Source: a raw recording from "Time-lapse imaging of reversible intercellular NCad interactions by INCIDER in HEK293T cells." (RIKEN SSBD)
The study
The authors use INCIDER-1, a two-part indicator designed to fluoresce green where N-cadherin binds across cells. Two separately transfected populations of live human HEK293T cells are mixed: one expresses N-cadherin with ddGFP-A (NCad-GA), the other N-cadherin with ddFP-B1 (NCad-B1). Cells were imaged every 30 min from seeding.

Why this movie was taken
10 mM EGTA, which chelates the extracellular calcium N-cadherin binding needs, was added at 120 min. Only three frames are shown, at 180, 210 and 240 min after seeding (60, 90 and 120 min in EGTA); the untreated period and first hour of EGTA are absent. Top left: merge of INCIDER-1 (green; may include autofluorescence and debris), mCherry-NLS marking NCad-GA cells (red) and miRFP670-NLS marking NCad-B1 cells (blue). Top right: green alone, in grey. Bottom left: DIC. Bottom right: fluorescence over DIC. Channel labels are inferred; markers may not be confined to nuclei; brightest blue saturates. Single confocal plane, each panel 132 µm wide. Frames are not aligned and focus may differ by up to 1 µm; fluorescence is smoothed at fixed contrast, with green strongly brightened.

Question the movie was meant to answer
What happens to the INCIDER-1 signal at contacts between the two cell populations, and to the contacts themselves, during the second hour in EGTA?

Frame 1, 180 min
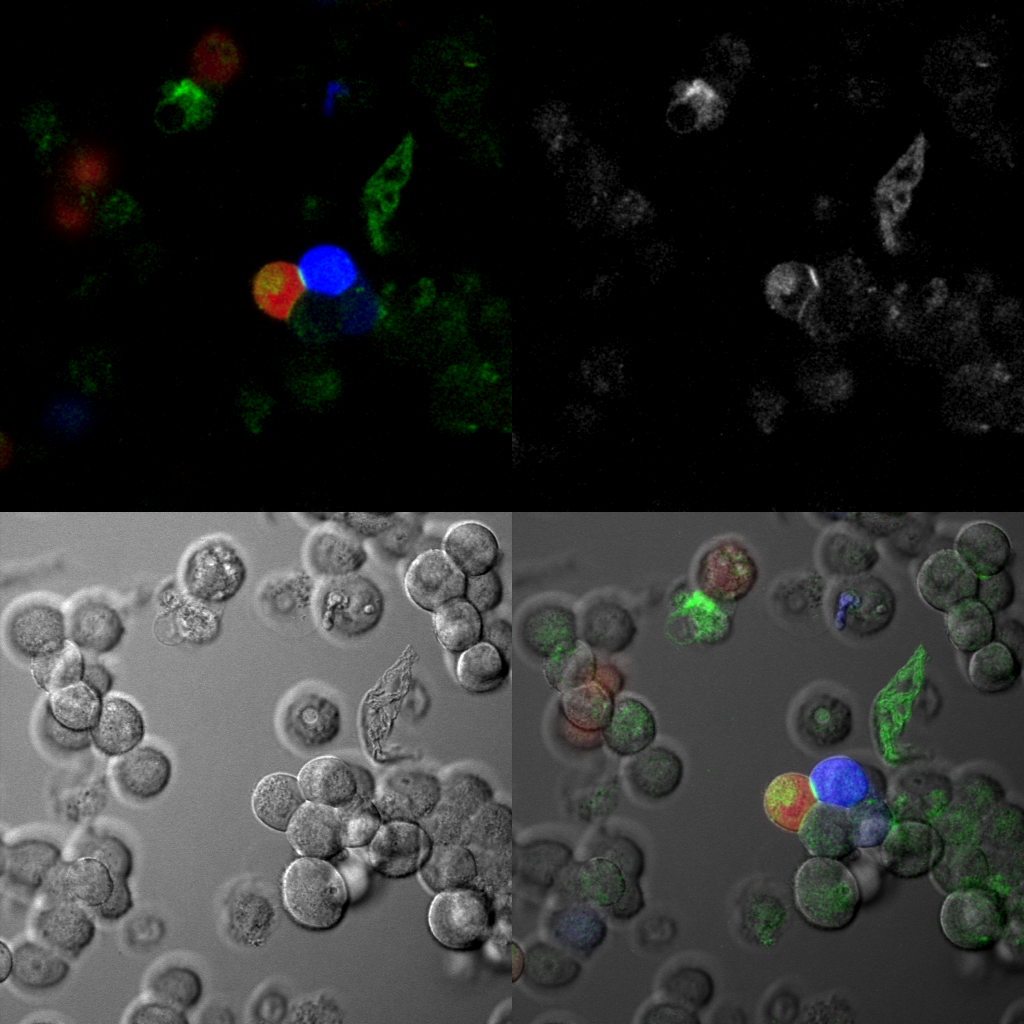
N-cadherin molecules on neighbouring cells bind through their outer domains, which calcium keeps rigid enough to engage. INCIDER-1 splits a reporter across that bond: ddGFP-A is dim alone and ddFP-B1 is essentially dark, but pairing makes ddGFP-A bright. Because this pairing is generally reversible, EGTA should loosen the cadherins and dim the junction, unless some bonds or the reporter pair itself hold on. The experiment tests whether signal and adhesion are lost together.

After an hour in EGTA, one mixed pair is still joined and still reporting. INCIDER-1 forms a narrow bright line, about 5 µm long, exactly where the mCherry-marked NCad-GA cell abuts the strongly miRFP670-marked NCad-B1 cell; DIC shows them pressed together. The NCad-GA cell's interior and free edge are fainter, probably from unpaired ddGFP-A, partly in the secretory pathway, plus autofluorescence. Its border with the cell below is only weakly lit.

Most cells are round, many still clumped, including unmarked ones, so endogenous adhesion or incomplete separation may also hold cells together. Rounding could reflect EGTA or poor spreading after seeding. The bright crumpled body and vacuolated cell look like debris and a dying cell. Without earlier frames, prior signal loss cannot be judged.

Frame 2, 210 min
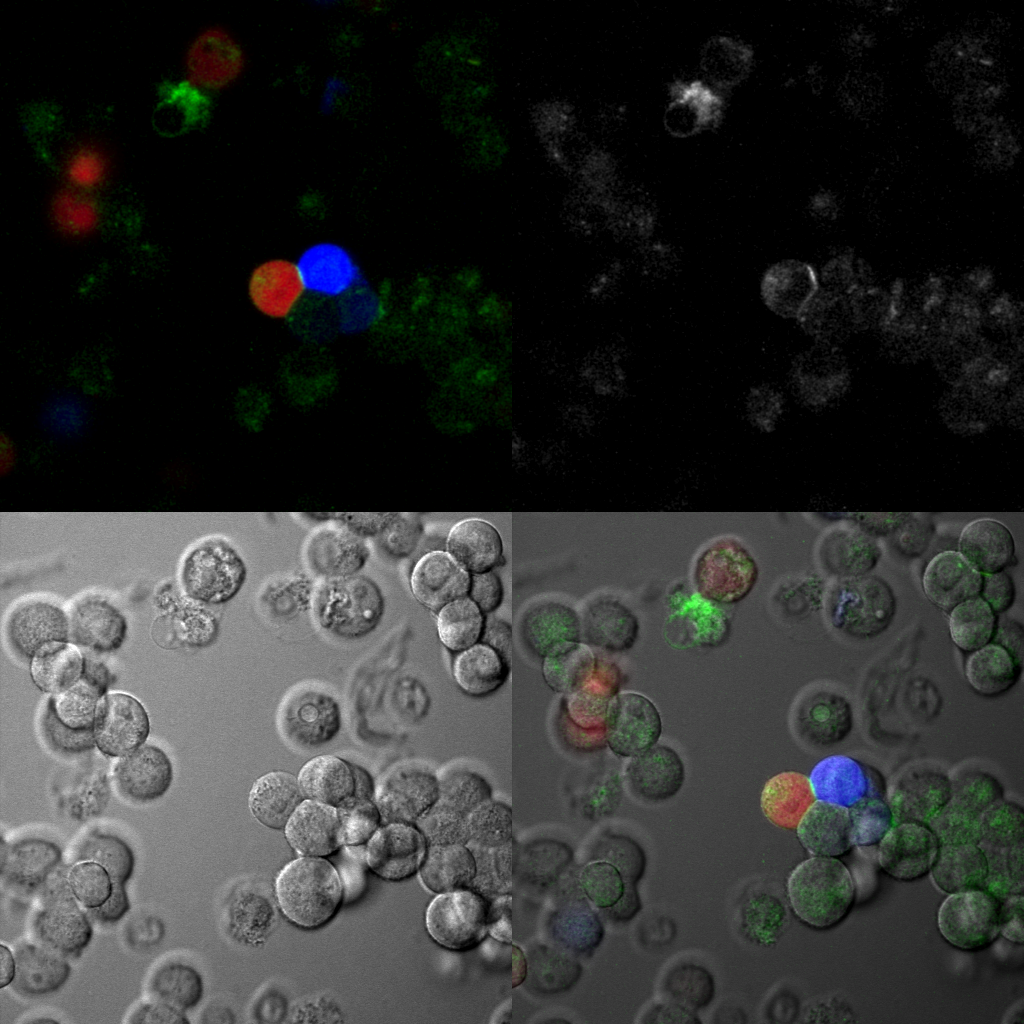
The junction between the NCad-GA and NCad-B1 cells seems to be losing reporter pairs while the two cells stay attached. INCIDER-1 still marks their interface over about the same 4–5 µm and with the same apparent width, but the line is roughly a quarter dimmer than at 180 min. DIC shows the same flattened contact, with no gap opening.

If the dimming is real, some cadherin bonds have probably let go without enough loss to part the cells. It is not specific to the junction, however: the NCad-GA cell's internal patch has faded by about half, and its weakly lit border with the third cell has also dimmed. Two NCad-GA cells elsewhere, blurred before, now show brighter mCherry, so a focal shift probably contributes, and bleaching is possible. The surviving signal could be a slow-releasing pool. In L-cell fibroblasts, chelating calcium quickly dims N-cadherin junctions but removes only about 10% of their tagged cadherin in an hour (PMC3847041). In purified N-cadherin fragments, removing calcium is thought to trap existing dimers, and ddFP pairing may add some hold here.

Unmarked clumps also persist with only small rearrangements, so the lasting contact need not depend on the tagged cadherins alone. HEK293T cells carry their own N-cadherin, which drives their calcium-dependent clumping (PMC5936767).

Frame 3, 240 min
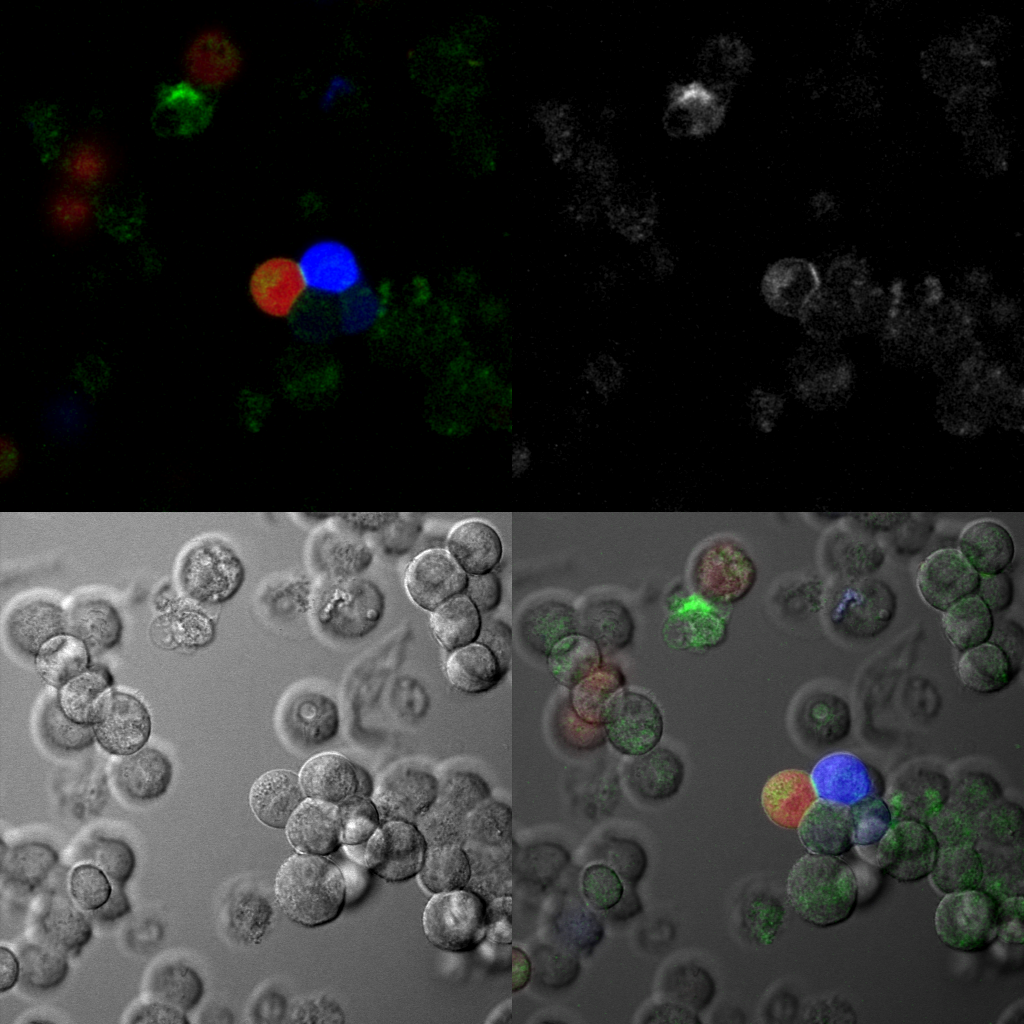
The NCad-GA and NCad-B1 cells remain joined after two hours in EGTA, but their junction has gone on losing signal. INCIDER-1 persists over the same interface, yet it has dimmed by roughly another quarter since 210 min, a step as large as the previous one, leaving the line a little over half as bright as at 180 min. DIC shows the contact still flattened, with no gap.

The NCad-GA cell's internal patch has partly returned, to about two-thirds of its 180-min brightness, so focus change or movement of that pool explains at least part of its earlier fading. The junction dimmed while the patch brightened, so real loss of pairing is more plausible over this interval than over the last. It is not proven in one plane: a short streak at a contact among unmarked cells has faded by a similar fraction, so focus or bleaching could contribute.

The second hour therefore looks like slow, continuing and incomplete release. Trapped cadherin dimers, ddFP pairing or both probably preserve the remaining signal. The neighbouring unmarked clumps also stay together, so other adhesion, including untagged N-cadherin that has not released, could be holding this pair. One pair, without a pre-EGTA frame or untreated control, cannot separate these explanations or show how much signal was lost earlier.

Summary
N-cadherin joins neighbouring cells through outer domains that calcium holds rigid. INCIDER-1 reports that bond because ddGFP-A on one cell brightens when it pairs with ddFP-B1 on the other. EGTA should therefore release the cadherins and dim the junction.

At 180 min, an hour into EGTA, one NCad-GA cell and one NCad-B1 cell were still pressed together, with a narrow bright line of INCIDER-1 along about 5 µm of interface. By 210 min the line was about a quarter dimmer, though no narrower. The NCad-GA cell's internal patch fell by about half too, so focus may have contributed. By 240 min that patch had partly returned while the junction lost roughly another quarter, which favours some real loss of pairing. The cells remained attached.

The surviving signal probably comes from trapped cadherin dimers, ddFP pairing or both. In L-cell fibroblasts, too, N-cadherin junctions lose only part of their cadherin in an hour without calcium (PMC3847041). Unmarked clumps also persisted, so other adhesion, including the cells' own N-cadherin (PMC5936767), could help hold the pair together.

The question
Partly answered. At the one clear mixed contact, INCIDER-1 dims in two similar steps, to a little over half its 180-min brightness by 240 min, and remains visible after two hours in EGTA. The contact does not open: DIC shows the two cells flattened together in all three frames. Signal therefore seems to fall without visible separation.

The movie cannot show how much signal EGTA removed in its first hour, because no earlier frames are present. Nor can it prove that the later dimming is EGTA-driven: it follows one pair in one plane, without an untreated control, and focus varies. A short streak at a contact among unmarked cells fades in parallel, so part of the fall may be focal or bleaching. The movie does not test whether residual N-cadherin bonds hold the cells.

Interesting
1. The NCad-GA cell's border with the dim third cell carries a weak line, brighter than the free edge beside it. It is brightest at 180 min and fades by 240 min. That neighbour could express a little NCad-B1, or its own N-cadherin could gather unpaired NCad-GA at the contact. Confidence is low. Contacts with untransfected and N-cadherin-knockout cells, and NCad-GA-only mixtures, measured in z-stacks, would separate these.

2. The NCad-GA cell's internal patch fades at 210 min and partly returns by 240 min. It could be a secretory or endocytic pool, perhaps including internalised cadherin, moving through the plane. The change is clear, but its cause is uncertain. Golgi and endosome markers, with surface-labelled N-cadherin followed in three dimensions, would test this.

3. A granular NCad-GA cell stays against a brightly green, vacuolated body throughout. The body may be a dying cell, with autofluorescence rather than INCIDER-1 giving its signal; the attachment could be passive or an early step in engulfment. Confidence is low. Spectral imaging, annexin V with a viability dye, and faster z-stacks would help.

